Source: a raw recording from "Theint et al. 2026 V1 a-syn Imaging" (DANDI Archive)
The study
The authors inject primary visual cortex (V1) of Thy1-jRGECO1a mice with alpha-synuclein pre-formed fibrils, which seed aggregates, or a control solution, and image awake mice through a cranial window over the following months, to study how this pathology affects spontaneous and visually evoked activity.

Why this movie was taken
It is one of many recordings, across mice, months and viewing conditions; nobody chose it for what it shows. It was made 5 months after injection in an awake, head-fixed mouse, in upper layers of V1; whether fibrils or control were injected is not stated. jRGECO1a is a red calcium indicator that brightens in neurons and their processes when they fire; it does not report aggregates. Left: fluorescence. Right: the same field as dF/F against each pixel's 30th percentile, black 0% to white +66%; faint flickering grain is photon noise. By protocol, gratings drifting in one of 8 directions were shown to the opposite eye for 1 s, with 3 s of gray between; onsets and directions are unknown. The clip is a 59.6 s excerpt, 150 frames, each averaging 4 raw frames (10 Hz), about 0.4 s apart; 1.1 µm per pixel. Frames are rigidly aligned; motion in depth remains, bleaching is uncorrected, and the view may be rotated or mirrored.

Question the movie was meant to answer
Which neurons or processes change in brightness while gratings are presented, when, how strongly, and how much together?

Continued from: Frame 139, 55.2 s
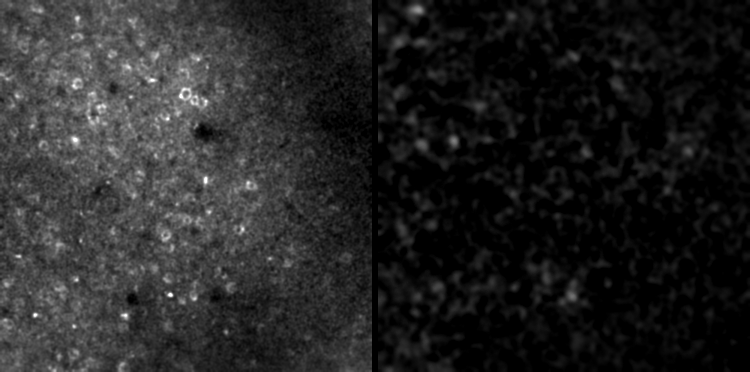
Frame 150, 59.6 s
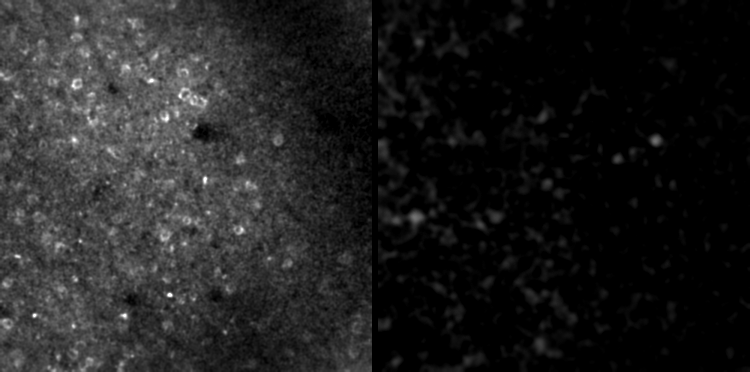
The network passes through its deepest trough, then fires as a widespread but quickly changing set of cells. From 55.6 to 57.2 s almost everything, shade included, is below baseline, lowest at 56.4 s. Stable structures lose some contrast too, but less than half as much, so lost light may explain part of this trough and falling neuropil calcium the rest. Within it, the isolated soma beside the shade brightens at 56.8 s and is stronger at 57.6 s, favouring its own firing.

At 57.6 s several widely separated somata flare; by 58.0 s most have dimmed and two others, mid-field and lower, lead, and at 58.4 s a lower soma reaches the top of the display as the neuropil peaks near 6%. At 58.8 s, the next stimulus point, these cells and the isolated soma drop and only weak sources brighten, including a lower mid-field soma that has answered at almost every cycle.

The isolated soma and an edge soma fire again at 59.2 s and fade by 59.6 s. Overall, sparse spontaneous-looking bursts and shared rises alternate with small, direction-like groups that return on the 4 s stimulus cycle.

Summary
Pyramidal neurons in upper V1 integrate feedforward, recurrent and arousal-related input. When they spike, calcium enters and jRGECO1a brightens; in this mouse line the signal halves in about 0.11-0.18 s (PMC6181368, anesthetized V1), so one-frame losses are normal and longer signals mean continued spiking. Firing was sparse and quickly shifting, but part of it was organised in time. At 2.8, 6.8, 10.8 s and every 4 s after, small groups switched on within one frame and faded over about a second. The same groups returned: an edge soma and its neighbour at 2.8, 14.8, 34.8, 46.8 and 54.8 s; the lower-edge soma, often with the filled source and vessel-side soma, at 6.8, 18.8, 38.8 and 50.8 s; and a third pair at 10.8 and 42.8 s.

Between these points, other cells fired less regularly, including the large ring-shaped cell and the isolated soma. The neuropil rose by up to about 10% and sank in field-wide troughs, deepest near 8.4, 21.6, 29.6, 40.4 and 56.4 s. Stable structures kept most of their contrast in the troughs, so lost light explains only part of them. Brain movement was clear around 25-28 s.

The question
The movie largely answers this, although stimulus onsets are not recorded. Of 150 bright spots examined, about 60 were locked to a 4.0 s cycle, against 0-2 at other periods tested and 3-4 in another mouse's recording without gratings. The switch point is most simply grating onset; a response to grating offset cannot be excluded. The strongest somata exceed the display's +66%, and neuropil changes are much smaller: its cycle average stands about 3% above its mean at the switch and about 3% below it 0.8-1.2 s later. Co-activity is partial and selective. Patterns of active cells in some cycles, 4 to 48 s apart, correlate at 0.6-0.76, beyond chance, as expected if the same direction, or a related one, recurred. Which direction drove which group is unknown. Much other activity, including the strong bursts near 12.8, 37.6 and 48.8 s, lies outside the switch points and may be spontaneous or arousal-linked. The movie cannot address fibril effects.

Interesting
1. The isolated soma fires often but falls silent at the switch: its signal drops between 2.4 and 2.8 s and at the matching step in all 15 cycles. It could be inhibited by gratings, or driven in the gray period or before an offset. I am confident of the timing, unsure of the cause. Logged stimulus times, varied grating durations and contrasts, and identification of its cell type would test this.

2. Neuropil and selective somata move apart: after the switch the neuropil falls in 14 of 15 cycles while the responding somata stay on for about a second. Surround suppression, or a brief onset input followed by inhibition, could do this; an offset response is the rival. Confidence is moderate for the pattern, low for the cause. Stimulus-locked trials, axonal imaging, pupil and running records, and a calcium-independent reference fluorophore would help.

3. The recurring groups mix neighbours (the edge pair) with cells hundreds of micrometres apart (the lower-edge soma and a soma near the opposite edge). Shared direction tuning is the likeliest link; local connections or neuropil contamination may add to it for neighbours. Confidence is moderate. Tuning curves from many labelled trials, signal and noise correlations against distance, and paired recordings would test it.

